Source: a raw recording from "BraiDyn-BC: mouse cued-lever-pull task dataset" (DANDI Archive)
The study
An open collection of wide-field cortical calcium imaging with behaviour, made to ask how cortex-wide activity relates to movement and changes over 15 sessions as water-restricted, head-fixed mice learn to pull a lever with the right forelimb within 1 s of a tone for water.

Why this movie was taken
It is one routine excerpt of many, not chosen for its content: training day 11, awake male VGluT1-Cre::Ai162 mouse, 212 days old. GCaMP6s in excitatory neurons reports population calcium, not single cells, through intact skull. Left panel: blue-excited fluorescence, fixed contrast. Right: blue minus violet dF/F, brighter = more active, against each pixel's 25th percentile in the clip, -7.1% (black) to +32.4% (white); some vessel signal remains. Olfactory bulbs at top, visual cortex at bottom, left hemisphere on left; the picture may be rotated or mirrored. 199 frames, 0-59.4 s, about 0.3 s each (9 raw frames averaged), so faster events are blurred. No spatial scale. Tones with successful pulls: 3.8, 23.4, 35.7, 52.8 s; water: 4.6, 23.7, 36.4, 53.3 s. Other pulls, many with licking, include 8.6-10.4, 13.7-14.4, 15.5-16.1, 19.1-19.6, 27.3-27.8, 31.4-31.8, 40.7-41.4, 44.5-45.0, 48.4-49.1, 56.5-57.0 s.

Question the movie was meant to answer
Does activity across the dorsal cortex change around tones, pulls, licking and water, and if so where and when?

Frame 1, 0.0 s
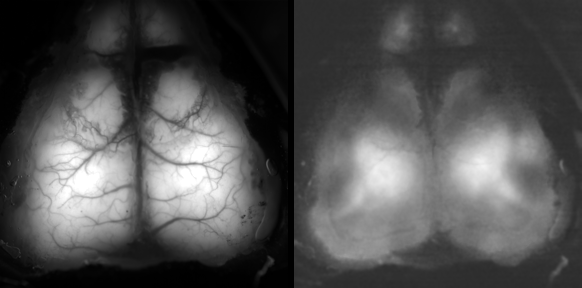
The dorsal cortex of an awake mouse is being read out through its excitatory neurons, whose GCaMP6s brightens as calcium enters during spiking and synaptic drive, so each point sums many cells and their processes. Frontal motor areas lie behind the olfactory bulbs, limb, trunk and whisker somatosensory areas occupy the middle, and retrosplenial and visual cortex lie at the back. Thalamic, callosal and neuromodulatory inputs normally couple the two hemispheres. The experiment asks how this network changes as a trained animal hears a tone, pulls with the right forelimb, licks and drinks. Forelimb commands and touch are mainly crossed, so a purely limb-related signal should favour the left hemisphere.

The cortex is already active, almost four seconds before the first listed tone. Excitatory populations on both sides are strongly raised in central-to-parietal cortex, probably limb and trunk somatosensory areas, with an arm running backward and outward around a much less active lateral patch, perhaps whisker cortex. Medial frontal and posterior visual areas are only moderately raised. This near-mirror symmetry suggests a shared state or bilateral body movement rather than one-sided forelimb use. Unlisted posture or locomotor movements could drive it, as could spontaneous activity; one frame cannot separate these.

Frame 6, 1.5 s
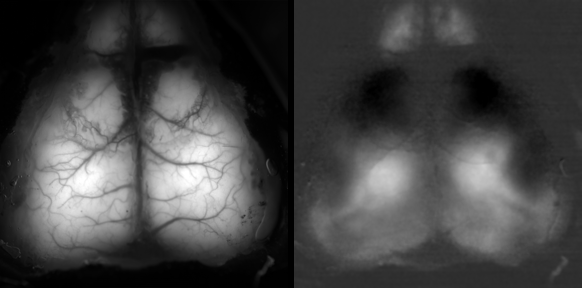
Frontal cortex disengages while limb and trunk somatosensory cortex stays active, so the shared state inferred earlier is splitting along the front-back axis. Excitatory populations in anterolateral frontal cortex, probably motor areas that include orofacial and licking territory, begin to fall on both sides by 0.6-0.9 s. The drop then deepens and spreads medially and backward, taking these areas below their clip baseline by 1.5 s, slightly more on the right. The parietal patches hold near their peak until about 0.9 s, then weaken and narrow, while posterior cortex stays moderately raised.

No listed tone or pull explains this. Less excitatory drive or more local inhibition, perhaps as a movement or arousal bout ends, could lower frontal firing, with GCaMP6s decay smoothing the fall. Incompletely corrected blood-volume change could exaggerate the negative values.

The olfactory bulbs brighten early, especially the right, possibly as sniffing drives their mitral and tufted cells; breathing was not reported.

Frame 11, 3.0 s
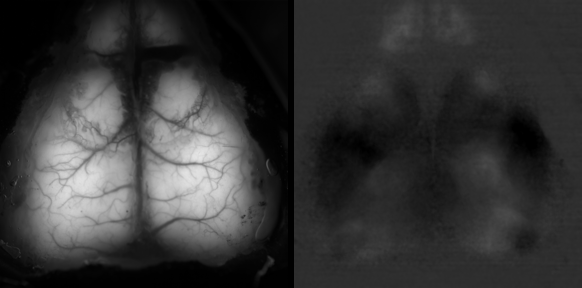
The cortex settles toward a quieter state before the first tone, as the active parietal populations disengage and the region of suppression moves. Body load averages only 0.1 of the session mean over 2-4 s, against 1.4 over the first two seconds, so the end of a movement bout probably removes limb and trunk feedback. Left limb/trunk cortex fades steadily from 1.5 s, while its right counterpart stays strong until about 2.1 s and then drops quickly, leaving only a faint remnant at 3.0 s. This lag argues against a purely shared, symmetric drive, and could reflect left-sided body input or unequal local recurrent activity.

The frontal trough, meanwhile, shifts backward and outward on both sides. Frontal populations recover toward baseline, with small anterolateral spots just above it by 3.0 s, as lateral cortex, probably forelimb and orofacial somatosensory areas with neighbouring whisker cortex, falls well below baseline. Such an ordered shift suggests a travelling lull, perhaps passed along corticocortical or thalamocortical loops, though separate areas losing input in turn or residual blood-volume signal could mimic it.

Posterior, probably visual, patches outlast left parietal activity until 2.7 s before fading, and the olfactory bulbs weaken too. With the tone still 0.8 s away, none of this is a tone response.

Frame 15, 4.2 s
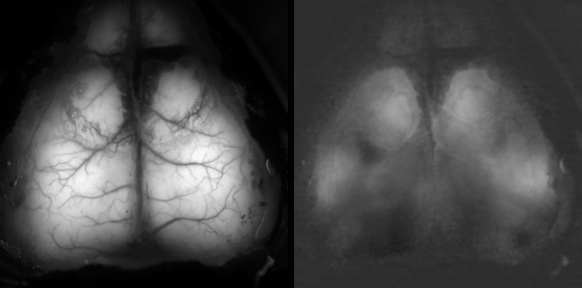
The cortex switches quickly from its lull to a bilateral frontal and lateral activation around the 3.8 s tone. The trough is deepest and broadest in lateral cortex at 3.3 s and then reaches posterolateral visual cortex at 3.6 s, supporting an ordered shift.

Medial frontal populations, probably secondary motor cortex, rise faintly at 3.6 s and strongly by 3.9 s, to about 10% above baseline, when lateral patches lying in probable whisker cortex join them. By 4.2 s the frontal signal reaches about 17% and excitation spreads between these areas, while visual cortex stays lower. The first lick contact comes at 4.3 s and the lever moves at 4.4 s, so at 3.9 s this activation is ahead of both. Tone-evoked arousal, whisking and pull preparation could all recruit it. The faint early frontal rise may be spontaneous rebound or tone response blurred by averaging.

Water has not arrived, so reward cannot be the cause. The near-symmetry, and a left patch in probable forelimb cortex that stays low, argue against right-forelimb drive alone.

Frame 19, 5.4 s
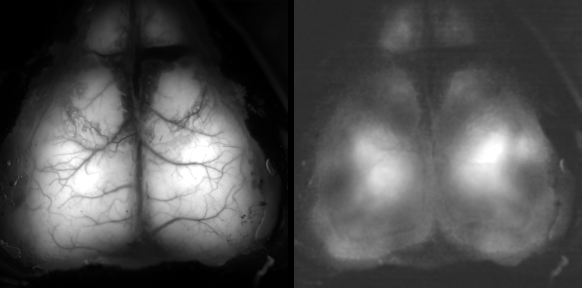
The cortex hands its activity from frontal and far-lateral areas to limb and trunk somatosensory cortex as the pull gives way to reward. Medial frontal populations fade by 4.5 s, first and most on the left, while parietal populations rise on both sides, more broadly on the right. These then build through 5.4 s, to about 27%. The left patch that stayed low at the tone, probably forelimb cortex, fills in only between 4.8 and 5.1 s, giving the left focus a second, anterolateral lobe. The lateral areas active at 4.2 s fall back toward baseline.

Movement feedback from limbs and trunk probably drives the parietal rise. It is already under way by 4.2-4.5 s, as the lever starts to move at 4.4 s, so it begins before the 4.6 s water and reward cannot have started it. Its later growth accompanies a lever pull lasting to 6.0 s, continuous lick contacts and above-average body load (2.2 times the session mean over 4-6 s). The stronger right side again argues against right-forelimb input alone, and the pattern resembles that at 0 s, suggesting a recurring movement or arousal state.

The olfactory bulbs and posterior visual edge also rise by 4.5 s, perhaps through sniffing and arousal.

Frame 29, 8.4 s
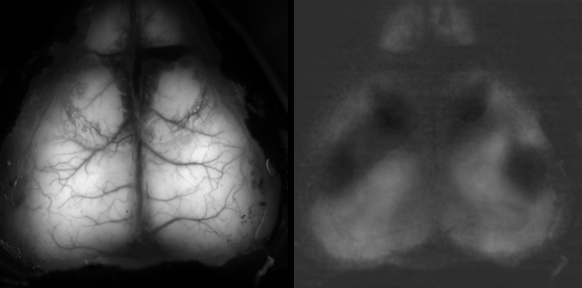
Limb and trunk somatosensory cortex sustains its activity well after water delivery, then disengages as a new lull spreads from frontal and lateral cortex. Excitatory populations stay near 30% on both sides through 7.2 s, the left peak more posterior and medial than the right. Lick contacts end at 6.3 s and the lever is still apart from a brief 6.8 s movement, so neither drinking nor pulling explains the last second of this plateau. Body load stays above average (1.4 times the mean over 6-8 s), which favours trunk and postural feedback.

The parietal fall is clear by 7.5-7.8 s and fast to 8.4 s. Medial frontal motor cortex and lateral, probably whisker, cortex drop below baseline. The left anterolateral parietal lobe also collapses, joining these lows, while its right counterpart persists. Unlike the earlier lull, the anterolateral frontal rim rises from 6.9 s to about 10% and stays raised as medial frontal cortex falls. This happens after lick contacts stop, so contact licking is not its driver; jaw, tongue or face movements that miss the spout could be.

Visual cortex remains moderately active as the olfactory bulbs fade from their 6-7 s high. The next pull starts at 8.6 s, so motor cortex is low just before it, perhaps through movement ending or inhibition; no preparatory rise is visible yet.

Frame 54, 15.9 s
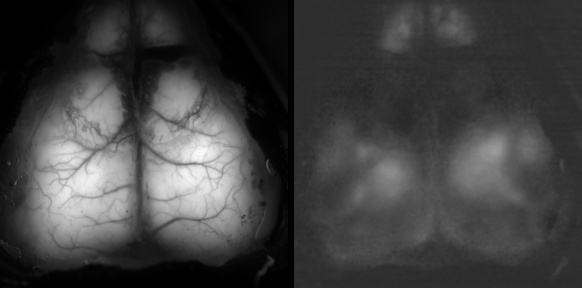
The cortex twice runs from frontal activation to its limb/trunk somatosensory pattern around pulls without tone or water, so neither is required. Medial frontal foci jump from below baseline to about 10%, and probable whisker cortex to about 15%, by 8.7 s, at the 8.6 s pull onset. Both parietal foci then rise, peaking at 9.3-9.6 s while the lever is still held, and largely fade by 10.8 s. Movement feedback probably drives them, and their bilaterality suggests whole-body posture as well as the forelimb.

A patterned lull follows: by 12.0 s anterolateral somatosensory cortex and medial posterior, probably retrosplenial, cortex are low, while visual areas are raised. Frontal motor populations, however, are already active at 11.4 s, anterolaterally first, then broadly from 12.3 s. They stay raised for over a second and spread laterally to peak at 13.8 s, at the 13.7 s pull onset, while parietal cortex is low until then. A lead this long is not averaging blur; it favours preparation, small unlisted movements or arousal over a purely auditory response. By 14.7 s the pattern has reversed.

Parietal activity dips and recovers by 15.9 s, in the next pull, while frontal cortex stays near baseline, so not every pull brings a frontal surge. The olfactory bulbs also brighten from 14.7 s, perhaps through sniffing.

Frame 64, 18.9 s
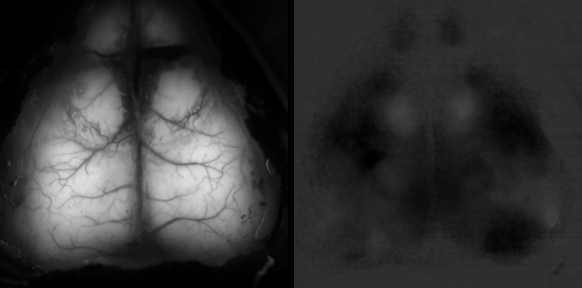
The cortex repeats the ordered shutdown seen at 0.6-3.6 s, now without a tone or water. Limb and trunk somatosensory populations keep strengthening on both sides to about 16.8 s, after lick contacts end at 15.9 s and the pull ends at 16.1 s, so neither explains them. Body load averages twice the session mean over 16-18 s, so continuing trunk and postural movement probably does. Visual cortex and the olfactory bulbs rise with them.

Anterolateral frontal cortex already falls during this peak and is deeply suppressed by 17.4 s. The low then moves outward and backward as parietal activity collapses between 17.4 and 18.3 s. Visual cortex falls last and unevenly: the left stays raised at 18.3 s, while the right is clearly low by 18.9 s. This recurrence favours a network sequence, probably linked to a movement or arousal bout ending, though residual blood signal could deepen the lows.

Medial frontal motor populations recover first, from about 18.3 s, and form faint paired foci just before the 19.1 s pull. This may be early preparation or simply rebound.

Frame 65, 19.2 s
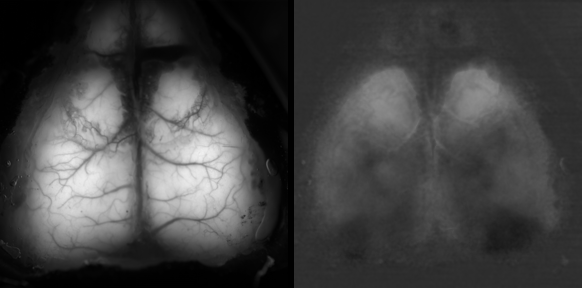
Frontal cortex switches on abruptly around the onset of the 19.1 s pull. The faint paired medial foci of 18.9 s become strong bilateral activation within one frame, from about 2% to 12%, and the suppressed anterolateral frontal populations, probably motor areas with orofacial territory, join them. With no tone or water here, as at 8.7 and 13.8 s, this surge strengthens the case for movement initiation, whisking or arousal over an auditory response. The earlier foci now look more like a preparatory ramp, though 0.3 s averaging cannot place the surge before or after the first lever movement.

Recruitment is graded: lateral, perhaps whisker, cortex and midline retrosplenial cortex rise modestly, limb/trunk somatosensory cortex only recovers toward baseline, and right visual cortex stays suppressed. Motor drive therefore appears to lead limb feedback, as at 3.8 and 13.7 s. Near-symmetry again suggests a bilateral act or state beyond the right forelimb. Sharp vessel outlines suggest some residual blood signal, but this would not produce the broad frontal rise.

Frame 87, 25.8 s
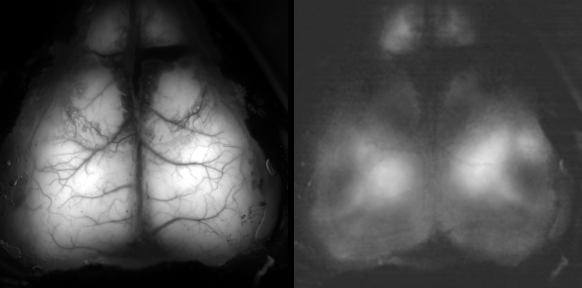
The cortex runs the frontal-to-parietal sequence twice, once after the unrewarded pull and once through a rewarded trial. By 20.4 s limb and trunk somatosensory populations are active on both sides while frontal cortex has fallen, so water is not needed for this handover. A lull follows by 21.3 s, with visual cortex low, deeper on the left.

Paired medial frontal foci are strong by 22.2-22.5 s, with a lateral focus strongest on the right. At 22.8-23.1 s activity forms a midline band from medial frontal to retrosplenial cortex, each about 10% above baseline, flanked by limb cortex that sinks below it. All this precedes the 23.4 s tone, so the tone cannot have started it. Body load is low over 22-24 s (0.4 of the mean), so quiet readiness or a spontaneous mode fits better than an overt movement. The band then fades and the left lateral focus catches up by 23.7 s, as the pull and licking begin; these foci lie in front of the quiet, probably whisker, patch, so they are probably orofacial cortex.

Parietal cortex is still low at water delivery, rises by 24.6 s and is strong by 25.8 s, more broadly on the right. The pull and lick contacts last to 25.4 s and body load doubles, so movement feedback probably drives this. The olfactory bulbs brighten with both parietal phases, perhaps through sniffing.

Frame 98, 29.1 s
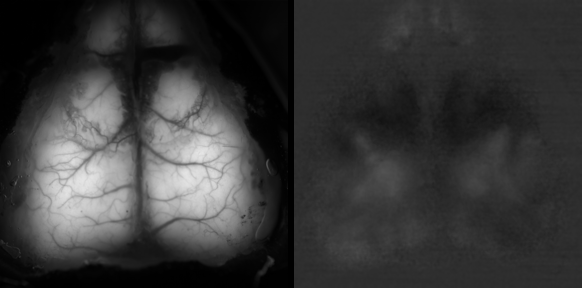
The cortex holds its limb/trunk somatosensory state past the end of drinking and through the 27.3-27.8 s pull, then shuts down. Both parietal foci stay strong, the left widening into its anterolateral lobe by 27.0 s, as the anterolateral frontal rim, perhaps orofacial motor cortex, rises on both sides to about 13% at 27.3 s. No lick contact is recorded between 25.4 and 27.4 s, so licking at the spout sustains neither; body load is 1.6 times the session mean, so posture probably sustains the parietal foci. The rim could reflect mouth or face movements the sensor misses, or preparation to lick.

Medial frontal populations remain comparatively low and show no surge at this pull, as at 15.5 s. The frontal surge may therefore mark the start of a movement bout rather than every lever pull, though averaging could hide a brief one.

After the pull, frontal suppression starts as paired medial patches, clear at 28.5 s while the rim is still raised, and spreads outward by 29.1 s. This differs from the first lull, which began anterolaterally. Parietal activity weakens gradually, then collapses after 28.5 s, leaving faint remnants, with left visual cortex slightly raised. Lost movement feedback or falling arousal probably contributes.

The olfactory bulbs drop sharply during the pull, by 27.6-27.9 s, and partly rebound at 28.5 s, so they do not simply follow parietal cortex; altered sniffing is possible.

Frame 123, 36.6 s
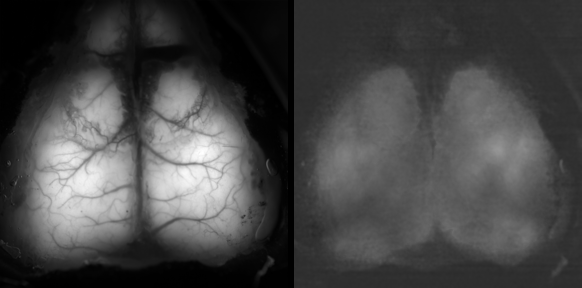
The cortex cycles through two frontal activations, and the second ends in cortex-wide recruitment around reward. After the lull, anterolateral frontal populations are active by 30.3 s, over a second before the 31.4 pull, while somatosensory cortex is suppressed. At 30.6 s a midline band joins medial frontal to retrosplenial cortex while limb and orofacial cortex sink deeply. At the pull, broad frontal cortex and lateral, probably orofacial, foci are strong on both sides. Limb/trunk cortex reaches only about 13% at 32.4 s and is nearly gone by 33.0 s, so the handover varies in strength, perhaps with how much the animal moves.

Retrosplenial cortex alone is raised at 33.6 s. By 34.2 s frontal cortex is raised again as visual cortex falls deeply, with whisker patches joining at 34.5-34.8 s. From 34.5 s to the 35.7 s tone, activity runs from medial frontal to retrosplenial cortex, flanking deeply suppressed limb areas. Body load is only 0.1 of its mean, so the animal is almost still. Mice also reduce body movement before self-initiated lever pulls (PMC9671502), so readiness is plausible, as is a spontaneous mode; the tone cannot have started it.

At 36.6 s, just after water and into the 36.2-38.6 s pull, nearly all cortex is raised, most in the right forelimb and orofacial areas. A similar flat rise came at 19.5 s without reward, so water is not required. Movement, arousal and licking probably combine, though residual blood signal could add.

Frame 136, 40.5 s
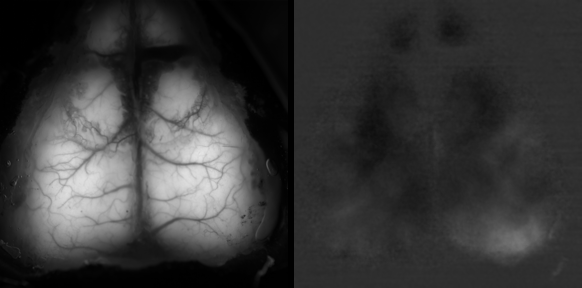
The cortex hands its reward-time activation to limb and trunk somatosensory areas, then shuts down. By 37.2 s frontal populations have fallen, the left first, while parietal foci rise on both sides. These strengthen to about 38.4 s, the right peaking in its anterolateral lobe. Feedback from posture and drinking probably sustains them; the right bias again argues against right-forelimb input alone. The probable whisker patch stays comparatively quiet, so vigorous whisking is not an obvious driver.

The shutdown resembles the one at 28.5 s: paired medial frontal areas sink from 39.3 s while the anterolateral rim, perhaps orofacial motor cortex, stays raised to 39.9 s. Parietal activity then collapses by 40.5 s, and the olfactory bulbs swing from strongly active at 39.3 s to below baseline, possibly as sniffing changes.

Right visual cortex alone remains clearly active. The left outlasted it at 18.3 s, so the lingering side is not fixed. Frontal cortex is still low 0.2 s before the next pull, with no preparatory rise visible.

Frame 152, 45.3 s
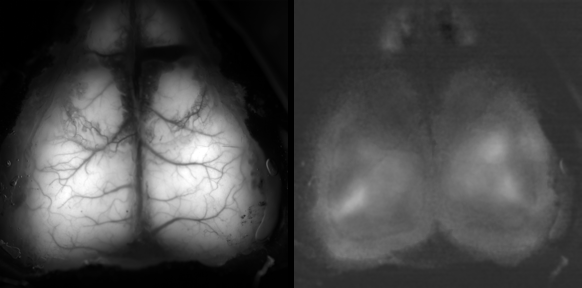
The cortex enters its limb/trunk somatosensory state around two unrewarded pulls, reaching it by different routes. By 41.4 s, as the first pull ends, both parietal foci and visual cortex are raised, while frontal cortex never exceeds about 2% at any point in the pull. A frontal surge is therefore not a fixed prelude, even to a pull that follows a lull. Parietal activity peaks around 42.0 s, after the pull and its lick contacts, and is now stronger on the left, with bright olfactory bulbs. Body load is below average here (0.5 falling to 0.4), so large movements do not explain this smaller peak; delayed sensory feedback, sniffing or slow indicator decay may.

Shutdown is uneven: frontal cortex sinks first, more on the right, by 42.3-42.6 s, then by 42.9 s lateral, probably whisker, cortex is deeply low while rounded parietal remnants persist. Weak frontal activity returns by 43.8 s, and the right lateral patch, probably whisker cortex, rises from 43.5 s, about a second before the second pull at 44.5 s, possibly through whisking.

At 45.3 s, after that pull, parietal populations are strongly active again. The brightest spots are a right anterolateral focus, perhaps forelimb cortex, and narrow bands behind whisker cortex on both sides, the left brighter. This suggests bilateral limb or postural feedback. The olfactory bulbs dip below baseline around 45.0 s, during the lick contacts, so they do not follow parietal cortex.

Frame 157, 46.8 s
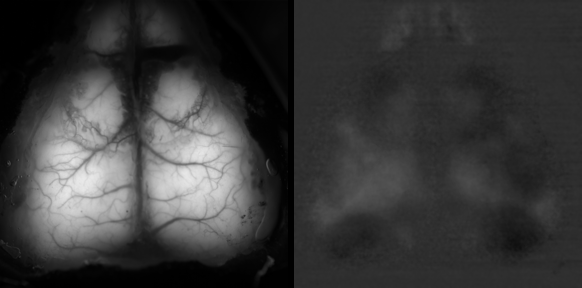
The cortex shuts down again, frontal areas first, about half a second after the 45.0 s pull ends and with no tone or water. Frontal motor populations fall below baseline on both sides by 45.9 s, while limb/trunk somatosensory cortex is still active. The right anterolateral focus, perhaps forelimb cortex, fades quickly over the same time, as expected if feedback from the pull is ending; the left band behind whisker cortex holds to 45.6 s before weakening.

Paired lateral patches in front of whisker cortex outlast the frontal fall and stand out at 46.2 s, then fade. They are perhaps orofacial cortex, but the last lick contact was at 45.0 s, so contact licking does not drive them; other mouth or face movement might. A brief lever movement at 46.3 s brings no frontal surge. Whisker cortex sinks meanwhile, deeper on the right. Visual cortex falls from 45.9 s, first on the right, and is below baseline by 46.8 s while parietal remnants persist, so here it goes down ahead of limb cortex.

The frontal lead strengthens the case for a recurring network sequence as movement or arousal wanes, but the changed place of visual cortex argues against a simple front-to-back wave, and residual blood signal could deepen the lows. Medial frontal cortex already recovers faintly at 46.8 s, 1.6 s before the next full pull, so simple rebound is as likely as preparation.

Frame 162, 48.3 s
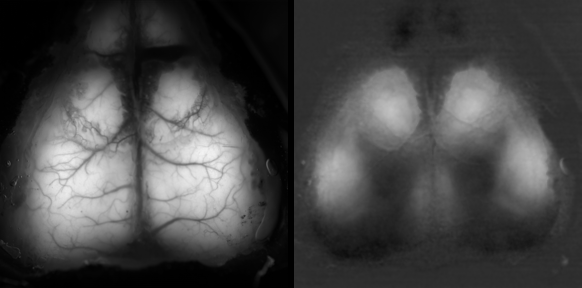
Frontal motor cortex builds toward the 48.4 s pull in a slow ramp followed by a surge, with no tone or water. The last parietal activity fades by 47.1 s as medial frontal populations strengthen on both sides. They spread anterolaterally by 47.7 s, then brighten sharply to 48.3 s. This lead of more than a second makes preparation likelier than the simple rebound weighed in the last note, though an unlisted movement could also drive it.

Lateral cortex joins late: a focus in front of whisker cortex, perhaps orofacial, appears at 48.0 s, and by 48.3 s activity extends backward, probably into whisker cortex. Whisking is therefore a plausible contributor here. Midline retrosplenial cortex also rises, while limb/trunk cortex remains low, consistent with little limb feedback before the pull.

Visual cortex stays suppressed, deepest around 47.4-47.7 s, then partly recovers. The olfactory bulbs fall deeply by 47.4 s, perhaps as sniffing changes, so they do not share the frontal drive.

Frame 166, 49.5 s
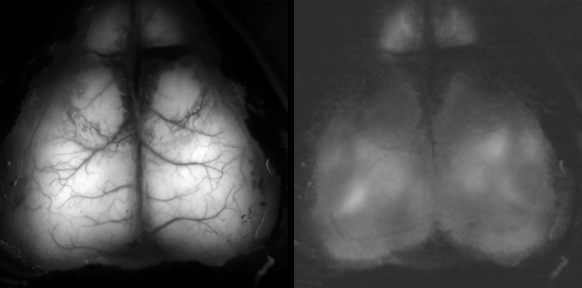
The cortex completes the frontal-to-parietal handover across the 48.4-49.1 s pull, without tone or water. Frontal motor populations are already past their peak at 48.6 s, early in the pull, and decline steadily to near baseline by 49.5 s, as expected if they are engaged more by starting the movement than by holding it. Midline retrosplenial cortex stands out at 48.6 s; it then stays raised but loses its outline as neighbouring limb and visual areas rise to meet it.

The lateral activation breaks up rather than simply fading. By 48.9-49.2 s probable whisker cortex quietens between a focus in front of it, perhaps orofacial and coinciding with lick contacts at 48.6-49.1 s, and a narrow band behind it, clearest on the left. Limb/trunk cortex is already about 5% above baseline at 48.6 s and 9% at 48.9 s, and forms bilateral foci from 49.2 s, probably through feedback from limbs and posture. At 49.5 s the right anterolateral focus and left band again dominate, as at 45.3 s, so this asymmetry may reflect a repeated movement or fixed hemispheric differences.

Visual cortex rises from 48.6 s, before the olfactory bulbs, which brighten sharply only after 48.9 s, perhaps with renewed sniffing.

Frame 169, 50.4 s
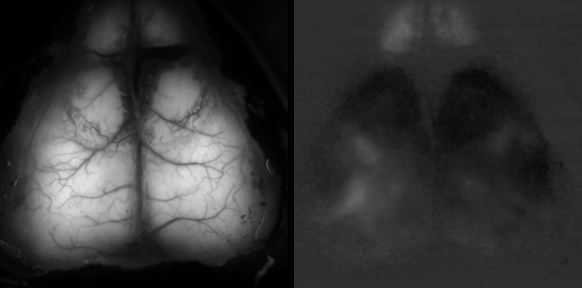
The cortex shuts down again within about a second of the pull ending, after only a brief limb/trunk somatosensory phase, with no tone or water. Frontal motor populations lead: they slip to about baseline by 49.8 s, form paired lows at 50.1 s, and are deeply suppressed out to the anterolateral rim by 50.4 s. Whisker cortex sinks alongside, much deeper on the right.

Somatosensory cortex disengages unevenly. The right anterolateral focus, perhaps forelimb cortex, fades from 49.5 s, while the left band behind whisker cortex peaks at 49.8 s and persists with an anterolateral spot at 50.4 s. Lingering right-body input could explain this left bias, but unequal local recurrence could too. The same right-first fading followed the 45.0 s pull, favouring a repeated movement or fixed hemispheric difference.

Visual cortex only returns to about baseline, and the olfactory bulbs fade slowly while still active, so sniffing may outlast the movement bout. Residual blood signal could deepen the lows.

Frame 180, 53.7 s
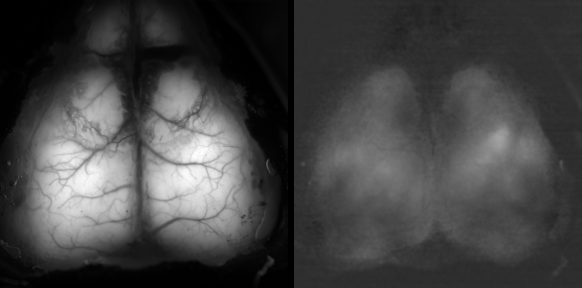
The cortex passes from near-global suppression through frontal activation to limb/trunk somatosensory recruitment, and the first handover starts before the 52.8 s tone. The last left somatosensory activity is gone by 51.0 s, and limb/trunk cortex is deeply low on both sides from then to 52.2 s. Medial frontal and retrosplenial cortex flicker up at 51.3 s, sink again at 51.6 s, then surge together by 52.2 s, as visual cortex sinks. This repeats the midline pattern before the second and third rewarded tones, with body load again low (0.2-0.4 of the mean), so quiet readiness or a spontaneous state is plausible; the tone cannot be the trigger.

Frontal activity does not grow further across the tone, and retrosplenial cortex fades. The left lateral cortex is faintly raised by 52.5 s, and weak paired lateral foci stand out by 53.1 s, strengthening at 53.4 s with the 53.2 s lever movement and first lick contacts. Pull or licking could recruit them, since part of the rise precedes the tone.

By 53.7 s, just after water, medial frontal cortex has declined and limb/trunk cortex is raised, strongest in the right anterolateral focus. Movement feedback probably drives this, again not simply from the right forelimb. The olfactory bulbs, near baseline by 51.0 s, stay low and do not join the reward-time rise.

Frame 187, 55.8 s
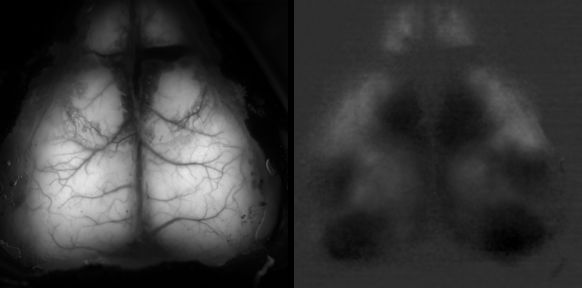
The cortex finishes the reward-time handover to limb/trunk somatosensory areas, then shuts down within about 2.5 s of water. Both parietal foci strengthen to 54.3-54.6 s, with the right anterolateral focus and a patch beside it, perhaps orofacial, standing out, while all of frontal cortex sinks. Posture, limb and drinking feedback probably drive this, since the pull and lick contacts last to 54.5-54.6 s. Parietal activity weakens from 55.2 s and leaves faint remnants at 55.8 s. Visual cortex goes down slightly ahead of it, deeper on the right: it is already at or below baseline at 55.5 s while parietal cortex is still raised.

Frontal cortex splits during the shutdown: paired medial motor areas sink further, but the anterolateral rim recovers by 55.2 s and is raised on both sides at 55.8 s. A raised rim also accompanied the lulls after the other three rewards, but weaker ones followed unrewarded pulls at 10.5, 33.0 and 46.2 s, so it is not specific to reward. No lick contact is recorded after 54.5 s, so the rim rises once spout licking stops; chewing, swallowing or face movements are possible drivers.

The olfactory bulbs rise from 54.3 s and are bright by 55.2 s, so they join the reward response late rather than not at all, perhaps through sniffing.

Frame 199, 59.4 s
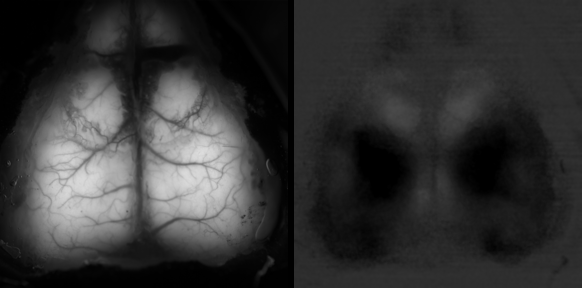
The cortex runs one last pull cycle, this time led by the anterolateral frontal rim rather than medial motor cortex. Rim populations strengthen on both sides, reaching about 9% by 56.4 s, just before the 56.5 s pull, while limb/trunk cortex is near baseline. Medial frontal areas only recover from their low, to about 3% during the pull, so preparation need not take the medial form seen before 48.4 s. Lick contacts are recorded only at 56.6-56.9 s, after the rim is already high, so it may reflect preparation to lick or mouth movements the sensor misses; a brief medial surge could be missed.

By 57.0 s, as the pull ends, limb/trunk and visual cortex have joined on both sides, probably through limb and postural feedback plus arousal. Activity then fades, with the rim and the left band behind whisker cortex still visible at 58.2 s.

Limb/trunk cortex collapses by 58.8 s, deeper on the left at first, as medial frontal foci emerge; right visual cortex falls later. At 59.4 s faint retrosplenial activity joins those foci, weakly resembling the states before the last three tones. No tone or pull is listed here and body load is low (0.2 of the mean), so this pattern can arise spontaneously, or from anticipation while the animal is still.

